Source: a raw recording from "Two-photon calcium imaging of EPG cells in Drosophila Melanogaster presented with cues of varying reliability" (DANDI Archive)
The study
The authors image EPG (head-direction, or compass) neurons in head-fixed Drosophila walking on an air-supported ball, and ask how cue reliability shapes the head-direction signal and how cues are combined and learned. Cues are a vertical stripe, wind, or both.

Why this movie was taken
It is one of many recordings across flies and cue conditions. Here wind is the only direction cue, in closed loop (it moves with the fly's own turns), before a block pairing stripe and wind. Adult female, fly 33, 60D05/GCaMP7f; brighter means higher calcium, a proxy for activity. The protocerebral bridge runs across the frame; each half maps the full circle of directions. Top: fluorescence, mean of 12 planes. Bottom: rise above each pixel's 20th percentile in this clip, where leftover brain movement can also show. Clip 0-59.49 s, 183 frames, about 0.33 s apart, each averaging 3 volumes; depth is lost. Motion-corrected in plane, smoothed, rotated 90 degrees, possibly mirrored; scale not recorded. The excerpt had the most turning of three random stretches. Cumulative heading: 175 degrees by 4.5 s, back to 51 by 13.5 s, 149 at 30 s, 518 by 46.5 s, 459 at 52.5 s, 626 at 58.5 s.

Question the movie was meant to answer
Where along the bridge is EPG activity over time, and how, if at all, does it relate to the fly's turning when wind is the only cue?

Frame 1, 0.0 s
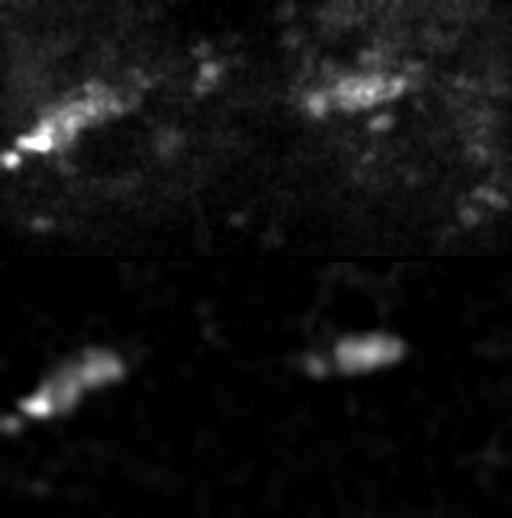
The EPG neurons hold the fly's sense of direction as a local patch of activity. From other work, each EPG cell has its dendrites in one wedge of the ellipsoid body, a ring, and sends its axon to one glomerulus of the protocerebral bridge. Local recurrent excitation and broad inhibition, partly through Delta7 neurons in the bridge, keep a single bump active on the ring. When the fly turns, PEN neurons push the bump around, while ring neurons carrying visual or wind information anchor it to the outside world. Because the two halves of the bridge each map the circle, one bump on the ring should appear here twice.

That is the state now: GCaMP7f reports high calcium in one stretch of each half, from the outer end toward the middle on one side, and in the inner to middle part on the other. The near-midline and far outer glomeruli are quiet by comparison. This matched offset, rather than mirror symmetry, fits two copies of one heading estimate. The brightest spot, at the outer end, is bright in raw fluorescence too, so part of it may reflect dense labelling.

One frame cannot show which heading this position stands for. The test is whether both patches move together as the fly turns with only wind to guide it.

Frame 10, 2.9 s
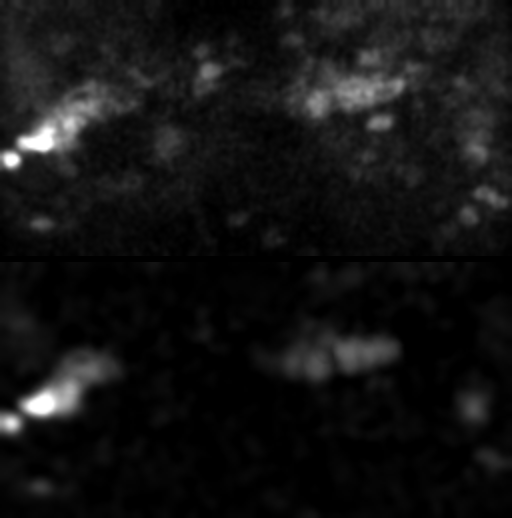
The EPG bump has begun to move, and it moves in both halves of the bridge together, but it falls behind the fly. It held nearly still for about the first 1.3 s, although the fly had already turned 56 degrees by 1.5 s. From about 1.6 s, calcium rises in the outer-end glomeruli of one half while the glomeruli nearer its middle dim. In the other half, activity spreads toward the midline as its original patch fades. One copy shifts outward and the other inward, so both travel the same way along the bridge, as expected for two copies of one heading estimate.

A new patch now appears at the far outer end of the second half. This is probably wrap-around: as the bump nears that half's inner edge, the outer glomeruli representing neighbouring directions join in.

The fly has turned about 135 degrees by now, yet the bump has shifted by only about one glomerulus, roughly a 45-degree step. The estimate therefore follows this turn in direction but not in size. PEN input, wind, or both could be moving it; they cannot be separated here. The lingering activity behind the bump may partly be slow GCaMP7f decay.

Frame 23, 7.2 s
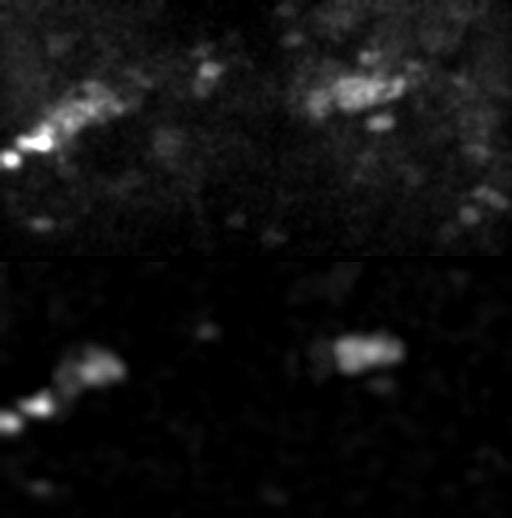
The EPG bump has reversed and is returning along the bridge, again in both halves together. Until about 4.9 s it stays near its shifted position, with the outer-end glomeruli of the first half most active. Then those glomeruli weaken, and by 7.2 s activity is stronger toward that half's middle. In the second half, the inner tail fades and calcium concentrates in the inner-to-middle glomeruli. The return is uneven: the outer end partly recovers at 6.5 s before dimming again.

The fly's heading peaks near 175 degrees at 4.5 s, is still 169 at 6 s and falls to 136 by 7.5 s, so the reversal fits the turn back. PEN input of opposite sign probably drives it, with wind perhaps helping. This time the bump moves about as far as the fly turns. Because it had under-followed the first turn, it is already back at about its starting position while the fly still faces some 140 degrees away, so the offset between bump and heading has changed since the start. The second half's far outer patch fades too, which supports wrap-around.

The outermost glomeruli of the first half stay bright, leaving a dimmer gap before the middle patch. GCaMP7f decay alone probably cannot explain signal lasting this long; continued local activity or dense labelling may contribute.

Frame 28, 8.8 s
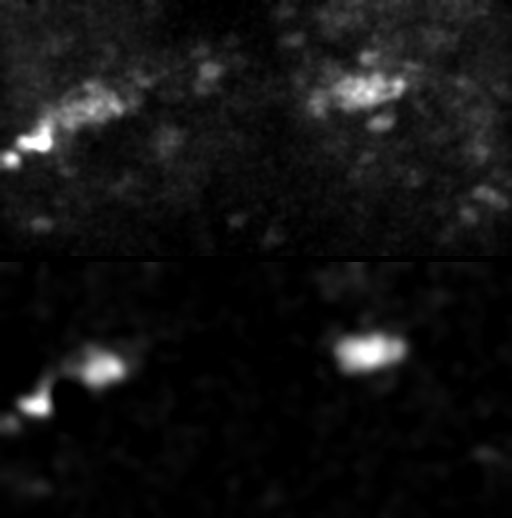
The EPG bump has nearly stopped shifting and is now strengthening in place, in both halves of the bridge. GCaMP7f signal climbs in the second half's inner-to-middle glomeruli from about 7.8 s, while the faint tail on their midline side disappears. In the first half, the middle patch also brightens, most on its inner side, as the fringe toward the outer end fades. Both copies are losing activity on the side they came from, as expected while a bump settles. Mutual excitation among the favoured EPG cells, with broad inhibition of the rest, probably sharpens it; movement-related drive could also raise it, and slow calcium build-up may contribute.

The fly's turn back is slowing at the same time, from about 22 degrees per second between 6 and 7.5 s to about 11 between 7.5 and 9 s, so the settling fits weaker PEN drive. The bump now sits beyond the place it held at the start, although the fly has not come back to its starting heading.

The first half's outermost spot dims while its neighbour stays bright beside a newly sharp dark edge. The brain hardly moves in the image plane here, so that edge more probably marks glomeruli that have fallen below their own usual level.

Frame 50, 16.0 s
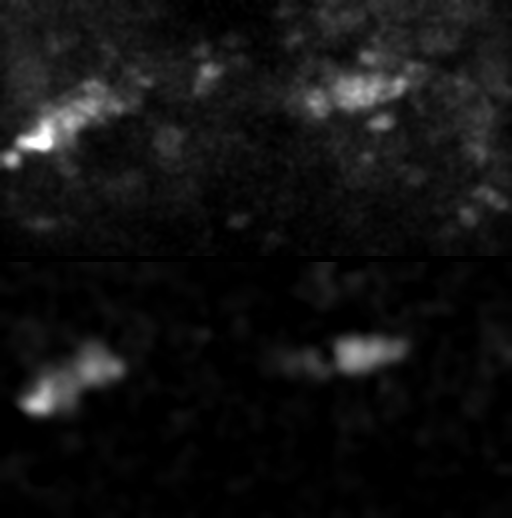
The EPG bump holds one position for about 6 s, then begins to shift outward in the first half and toward the midline in the second. From 8.8 to 13.7 s both main patches stay put, yet the fly turns slowly from about 119 back to 51 degrees in this time. The network therefore holds a steady heading estimate but fails to follow this slow turn, perhaps because weak PEN drive cannot dislodge a strong bump, or because the next glomeruli outward give little signal.

At 14.7 s faint calcium appears on the second half's midline side. By 16.0 s that tail is clear, and the quiet gap between the first half's middle and outer patches has filled. The fly has reversed and turned from 51 degrees at 13.5 s to 105 at 16.5 s, and the shift runs the same way along the bridge as in the first turn. PEN input probably pushes the bump again, with wind as a possible guide. Both main patches dim as activity spreads, perhaps because the bump is being redistributed or averaged while moving.

The outer signal dimmed until about 11-12 s, then partly recovered while the middle patch held, so it is not fixed labelling alone.

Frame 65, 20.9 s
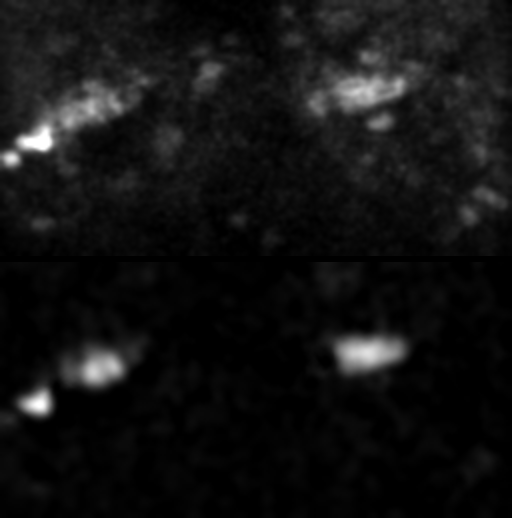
The EPG bump makes an excursion and then returns, following the fly out and back. Until 17.7 s, activity leans outward in the first half while the midline-side tail persists in the second, as the fly turns from 105 degrees at 16.5 s to 135 at 18 s. Both retreat from 18.3 s, with a weak partial rebound at 19.3 s. By 20.9 s calcium is again concentrated in the earlier hold position, stronger and more compact in both halves. The fly has turned back to 101 degrees by 19.5 s and 82 by 21 s, so the bump reverses with it, shifting by about one glomerulus for a turn of some 53 degrees. Opposing PEN drives during these turns probably produce the movement; wind could help, but self-motion alone would suffice.

The outermost signal of the first half behaves differently. It dims at 18.3 s, flares by 19.3-20 s and stays bright after the gap reopens, with no equally strong partner in the second half. It is therefore not a clean readout of the bump; separate local activity, dense labelling or movement in depth could contribute.

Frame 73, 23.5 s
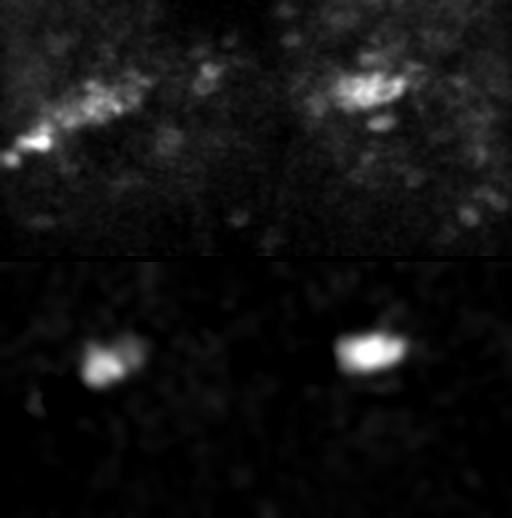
The EPG bump sharpens and makes a small shift, toward the midline in the first half of the bridge. Until about 22.2 s the main patches hold, while the fly's heading is also steady, 82 degrees at 21 s and 83 at 22.5 s. Then the first half's middle patch loses its outer fringe, and by 23.2 s the glomeruli on its midline side gain calcium. In the second half the core brightens, most in its outer part, while signal just on its midline side falls away. That is the matching direction, though the shift is slight. The fly turns back a little in the same interval, to 68 degrees by 24 s, so weak PEN drive opposite to the 15 s excursion probably produces it, with recurrent excitation and broad inhibition strengthening the core. Even a turn of about 15 degrees is thus followed by a visible shift within the bump.

The first half's outermost signal collapses between 22.2 and 23.5 s, while its raw fluorescence remains fairly bright. Dense labelling therefore probably supplies much of that raw brightness. The drop accompanies the inward shift, so this signal does follow the bump in part, although movement in depth remains possible.

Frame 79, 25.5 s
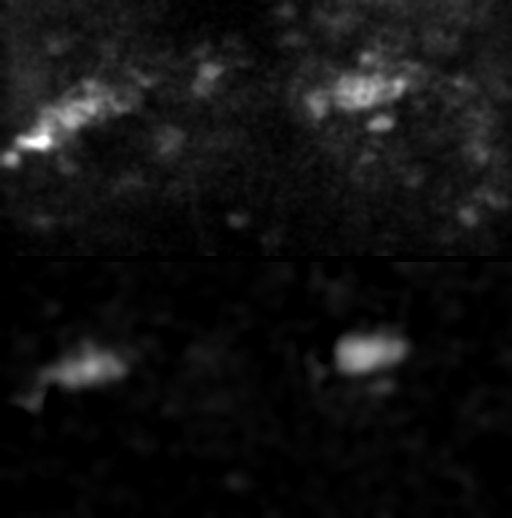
The EPG bump reverses its small inward shift and moves outward in the first half, while losing strength in both halves. The first half's core holds until about 24.2 s, when a faint outer tail appears. By 24.8 s that tail has joined the main patch and the midline-side fringe has nearly gone, so calcium is being redistributed along the bridge as well as dimming. In the second half the main patch mostly stays put, but its midline-side neighbour brightens in raw fluorescence. That is the matching direction, though weaker.

The fly has reversed too, from 68 degrees at 24 s to 102 at 25.5 s, so the bump turns round with it. PEN input of the other sign probably drives the shift, with wind as a possible guide. The dimming, clearest after 24.5 s, could reflect the bump spreading as it moves, or weaker movement- or wind-related drive. The first half's outermost signal returns only faintly by 25.5 s, again following the outward shift.

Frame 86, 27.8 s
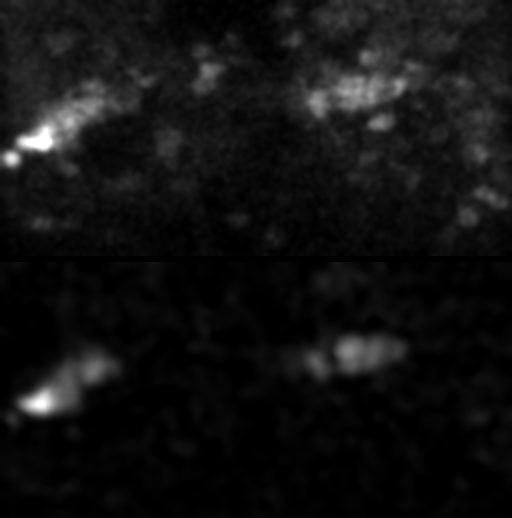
The EPG bump is now shifting more decisively, outward in the first half of the bridge and toward the midline in the second, as activity passes from one group of glomeruli to the next. The first half's outer-end glomeruli gain calcium by 25.8 s, hold at a moderate level, then climb from about 27.1 s to become that half's peak as its middle patch dims. In the second half, the midline-side neighbour stays faint until 27.1 s, then brightens while the main patch weakens. Both copies therefore change together, most clearly in the last 0.7 s.

The timing follows the fly: its heading pauses at about 100 degrees from 25.5 to 27 s, then climbs to 139 by 28.5 s. PEN input probably carries the bump, with wind as a possible anchor. The same outer-end glomeruli were active near the 175-degree peak, and since the 15 s excursion the offset between bump and heading has stayed nearly constant. That suggests a stable map over this stretch, although integrated turning alone could produce it as well as wind. The outer end outshines its partner in the second half, probably in part because of dense labelling.

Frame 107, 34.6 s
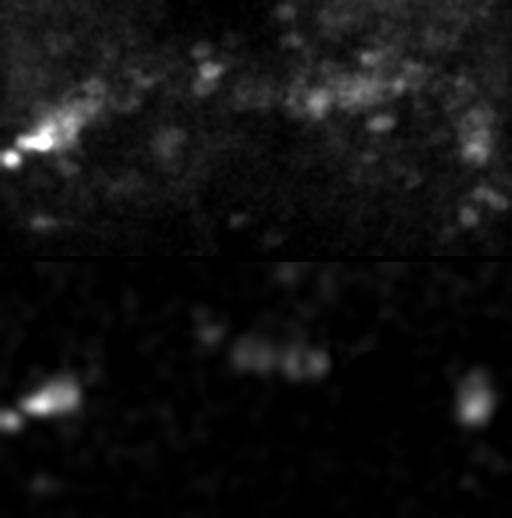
The EPG bump first slips back, then makes a fast jump along the bridge in both halves. Its outward shift lasts only to about 29.1 s; by 30.4 s the second half's core is compact again and the first half's middle patch has recovered, though its outer end stays active. The fly makes no matching turn back, its heading staying at 139-149 degrees from 28.5 to 31.5 s. The estimate has therefore fallen behind by about one glomerulus, through drift or a pull back to the earlier place. A faint midline-side tail returns in the second half by 33.3 s.

Between 34.0 and 34.6 s that half's long-held core collapses while calcium appears in glomeruli near the midline and, more strongly, at its far outer end. The first half loses its middle patch and keeps only the outer end. In the second half activity passes through the core's midline-side neighbour first, so this looks like rapid travel toward the midline and around the circle, a stronger repeat of the 2.9 s pattern.

The jump fits a burst of turning, from 167 degrees at 33 s to 226 at 34.5 s. PEN input probably drives it, with wind's share unresolved, and it makes up the earlier lag. The map between heading and bump position is thus approximate, but not lost.

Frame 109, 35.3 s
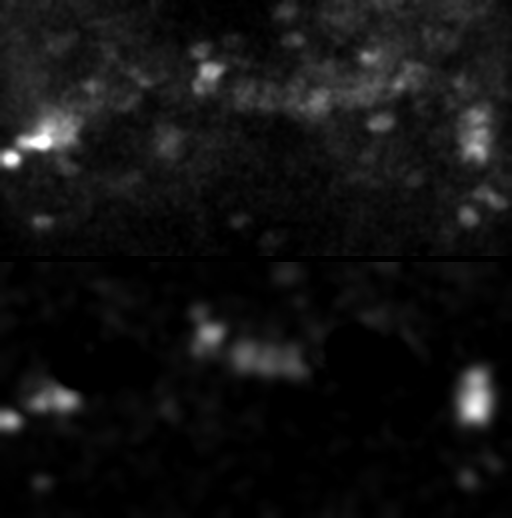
The EPG bump is still rotating in the direction of the jump. In the second half of the bridge, the near-midline activity loses its edge on the old core's side and strengthens toward the midline, as the far outer patch grows stronger and extends inward. In the first half the outer-end glomeruli dim from 35.0 s. These changes all run the same way along the bridge, as expected for two copies of a circular map.

The fly's turning has meanwhile slowed, from about 39 degrees per second before 34.5 s to about 9 after it. PEN drive from the burst, together with the bump catching up and slow calcium build-up, probably carries this last part of the shift, while broad inhibition, perhaps through Delta7 neurons, helps silence the middle glomeruli of both halves it has left.

At the first half's inner end a patch faint at 34.6 s brightens, but more slowly than the far outer glomeruli it should match. It includes compact round bodies, so EPG cell bodies, which may respond more sluggishly, probably contribute alongside glomeruli. The first half's outer end lies at the limit of the imaged area, so glomeruli matching the second half's near-midline ones may be partly out of view, which could explain why its outer patch fades without sliding onward.

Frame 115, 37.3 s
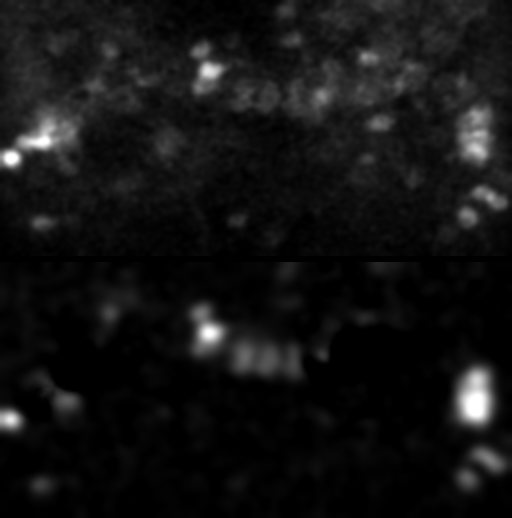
The EPG bump moves slowly through the wrap-around, with activity building at the ends it has reached rather than jumping onward. In the first half of the bridge, the outer-end patch loses most of its remaining signal, with a brief partial recovery around 36.3 s, while the inner-end patch brightens and becomes that half's clearest peak by 36.9 s. The second half's far outer glomeruli also strengthen, but its near-midline patch changes little, so the bump has not fully left it. The fly is turning slowly now, from 240 degrees at 36 s to 254 at 37.5 s, about 9 degrees per second, so weak PEN drive probably accounts for the slow advance, with recurrent excitation strengthening the newly favoured cells. The bump has regained about the offset from heading that it had during the 15-29 s turns; wind's contribution remains unresolved.

A separate round spot at the extreme outer edge of the first half also brightens while the second half's near-midline glomeruli stay active. That is where their partner in the first half should lie, so it may be the bridge's outermost glomerulus or an EPG cell body belonging to it. The small bodies beside the second half's outer end brighten together with that end, so they are probably EPG cell bodies or neurites sharing its activity.

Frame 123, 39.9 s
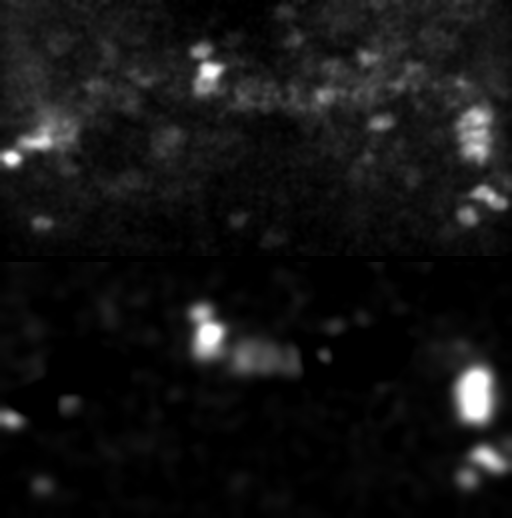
The EPG bump has largely settled in its new position, and it strengthens there more than it travels. The first half's inner-end patch stays that half's peak, while its outer-end patch fades almost completely. In the second half, calcium keeps rising in the far outer glomeruli; their inward part was the weaker at 37.3 s and nearly matches the rest by 39.9 s. A faint fringe farther inward appears from 38.2 s and comes and goes. This is a slow advance in the expected direction while the fly turns gently, from 254 degrees at 37.5 s to 287 at 39 s. Recurrent excitation probably builds up the favoured cells while broad inhibition keeps the middle quiet.

The near-midline patch barely changes, so the second half's bump still spans its wrap-around edge. The fly has just begun its fastest turn, 126 degrees between 39 and 40.5 s, yet the bump has hardly moved in response. The estimate is therefore lagging, probably because PEN drive takes time to shift a bump this strong, with slow calcium signals adding to the delay.

The spot beyond the first half's outer patch dims, while the small bodies beside the second half's outer end brighten with that patch. Shared EPG activity is therefore plausible for those bodies, though movement in depth could also explain it.

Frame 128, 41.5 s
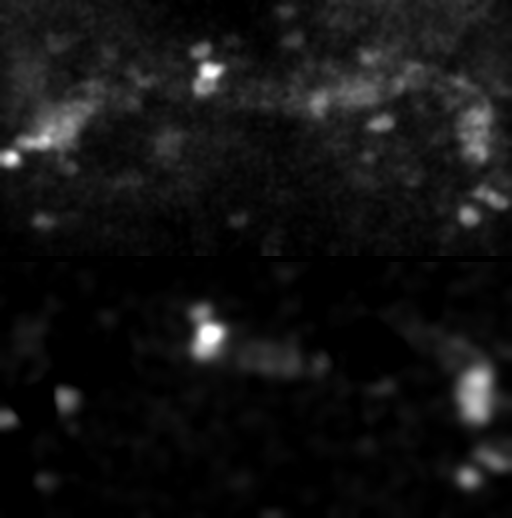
The EPG bump leaves its hold and probably starts to cross toward the middle glomeruli, as expected if it is completing a lap. The fly has turned to 413 degrees by 40.5 s and 441 by 42 s, that is 53 and 81 degrees after one full turn. In the second half, the fringe inward of the far outer patch strengthens to a peak near 40.5-40.9 s. The far outer patch then loses about two-fifths of its signal within a second, while raw fluorescence climbs in the inner part of the long-held core. The first half's outer-to-middle glomeruli brighten too. The rise-above-baseline signal hardly shows this, probably because these glomeruli were active for much of the clip and have a high baseline.

The order suggests onward rotation, carried by PEN drive and running a second or more behind the fly. It is not a clean sweep: the outer part of the core stays quiet and the near-midline glomeruli fade only partly, so activity is now spread over several places. A collapse and partial re-formation, or a jump back, remains possible.

The first half's inner-end patch and the round body beside the second half's outer end barely fade. Both are compact and slow, so they are probably EPG cell bodies and poor guides to where the bump is now.

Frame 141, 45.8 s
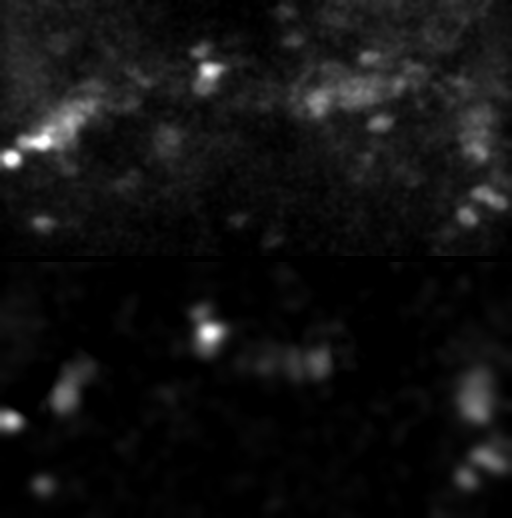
The EPG bump passes through an unsettled, divided state and then begins to resolve onto one place. From about 42 to 45 s calcium is shared between the second half's far outer glomeruli and a broad group from near the midline to the inner side of the core, so no single position is clear. The far outer patch dims at 43.5-43.8 s, recovers by 44.5 s, then drops sharply between 45.1 and 45.8 s. By then calcium is strongest on the core side of the near-midline group. In the first half the outer patch strengthens and extends toward the middle, the matching direction.

The fly keeps turning during this time, from 441 degrees at 42 s to 517 at 45 s, then stops at 518 by 46.5 s. Those values are 81, 157 and 158 degrees after one full turn, and the glomeruli now winning are those active when the fly earlier faced roughly 140-175 degrees. The network has therefore probably caught up with a completed lap, the old far outer activity yielding to the new site. The fast turn may have outrun the PEN-driven shift, leaving two competing groups until recurrent excitation and inhibition chose one. The path between them is not visible, and wind could have helped to select the winner.

The first half's inner-end signal weakens only gradually, probably because slow cell bodies contribute to it.

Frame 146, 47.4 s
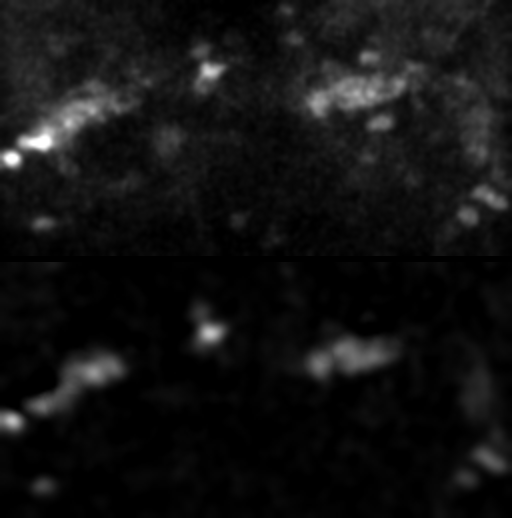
The EPG bump moves back into the long-held position, in both halves of the bridge and mostly within the last 0.7 s. Until 46.7 s it wavers: the second half's near-midline activity reaches toward the old core and retreats, while the far outer patch persists. By 47.1 s calcium enters the core from the midline side; by 47.4 s it fills the core, and the midline tail and outer patch have nearly gone. The first half's activity extends from its outer end into the middle, the matching direction.

The fly turns back at just this time, from 518 degrees at 46.5 s to 474 at 48 s, about 29 degrees per second. PEN drive from that turn probably carries the bump, and the backward shift is then what a working compass should show rather than an error. After one full turn 474 degrees is 114, a heading at which the bump also occupied this region between 15 and 28 s. The offset has thus come back to about its earlier value after a whole lap, although the unsettled crossing from 41 to 45 s was not clearly followed. Integrated turning and wind anchoring could each have restored it.

The first half's inner-end patch dims but remains, probably a slow cell-body signal rather than bump.

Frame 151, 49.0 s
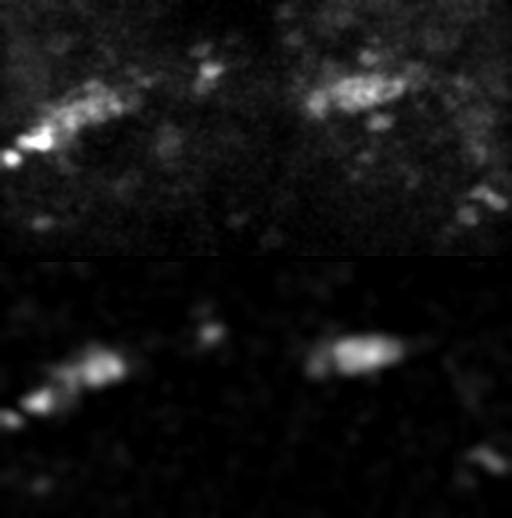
The EPG bump settles into its long-held position and sharpens there, in both halves of the bridge. In the second half, the core reaches high calcium by about 48 s and then holds, while its midline-side neighbours dim and the last far outer signal fades. In the first half, the middle patch strengthens mainly on its inner side as the bridge of activity toward the outer end thins, more slowly, by 48.4-49.0 s. Recurrent excitation with broad inhibition probably concentrates activity once the rapid shift ends. The fly has almost stopped turning, from 474 degrees at 48 s to 469 at 49.5 s, so a stationary bump is what its heading calls for.

The first half's inner-end patch also dims steadily, probably a slow remnant in cell bodies of EPG neurons that were active at the previous position. The outer-end spot instead rebrightens from 48.7 s as its neighbours fade, with no matching change in the second half, so I would not read that as renewed outward rotation.

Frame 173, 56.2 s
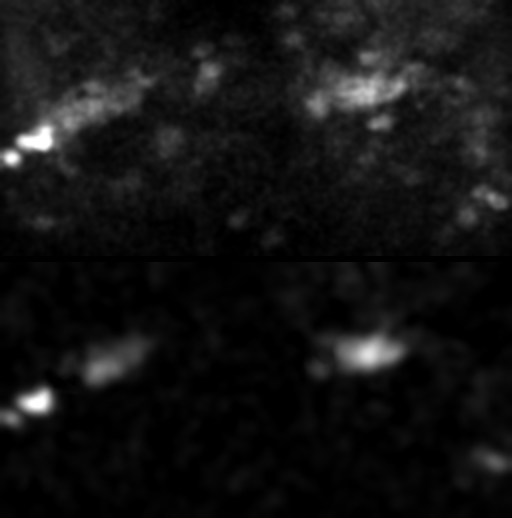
The EPG bump holds its position, makes a brief excursion, then returns while the fly keeps turning. Through 52.6 s the main patches stay put and become more compact, as the second half's midline-side neighbour fades and the first half's outer gap clears. The fly is nearly still in heading, from 469 degrees at 49.5 s to 459 at 52.5 s, so the hold is accurate. By 53.9 s calcium bridges that gap and the midline-side neighbour is active again, the paired shift seen earlier with rising heading. The fly turns 70 degrees between 52.5 and 54 s, yet the bump shifts by less than one glomerulus. By 56.2 s the gap has reopened, the second half's core is compact, and the first half's weakened middle patch extends toward the midline.

Heading has not gone back: it reads 547 degrees at 55.5 s and is still climbing. PEN drive probably starts the excursion, but the bump then slips against the turn, leaving the estimate some 70-80 degrees behind. Neither integrated turning nor wind holds the offset fixed here; recurrent activity may have pulled the bump back to its strongest position.

The first half's outer spot stays bright after the return, again separating from the bump. Its inner-end patch fades over several seconds, in keeping with a slow cell-body signal.

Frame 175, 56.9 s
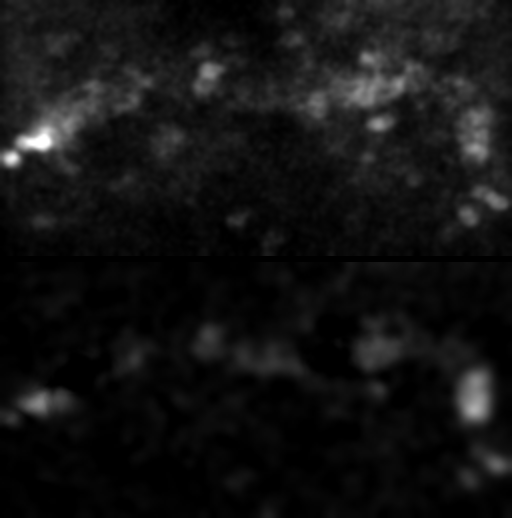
The EPG bump leaves its long-held position in a fast jump, and both halves of the bridge take part. At 56.5 s the second half's core is only slightly weaker, but its far outer glomeruli are already gaining calcium. By 56.9 s they are that half's brightest patch, the core has largely collapsed, and weaker activity has appeared near the midline. In the first half the middle patch fades, the inner-end patch reappears faintly, and the dimmer outer signal extends slightly inward. This resembles the 34.6 s arrangement, with the bump straddling each half's wrap-around.

The fly makes a second burst of turning at this time, from 547 degrees at 55.5 s to 615 at 57 s. The jump covers more of the map than that burst alone would call for, so the bump is probably also making up the lag left by the first burst. PEN drive probably starts it, with wind's share unresolved. The route is unclear: rising heading earlier went with travel toward the midline in the second half, yet here the core's midline-side neighbour dims, near-midline and far outer glomeruli rise together, and a faint trail lies outward. Opposite rotation, or the old bump collapsing as a new one forms, therefore remains possible.

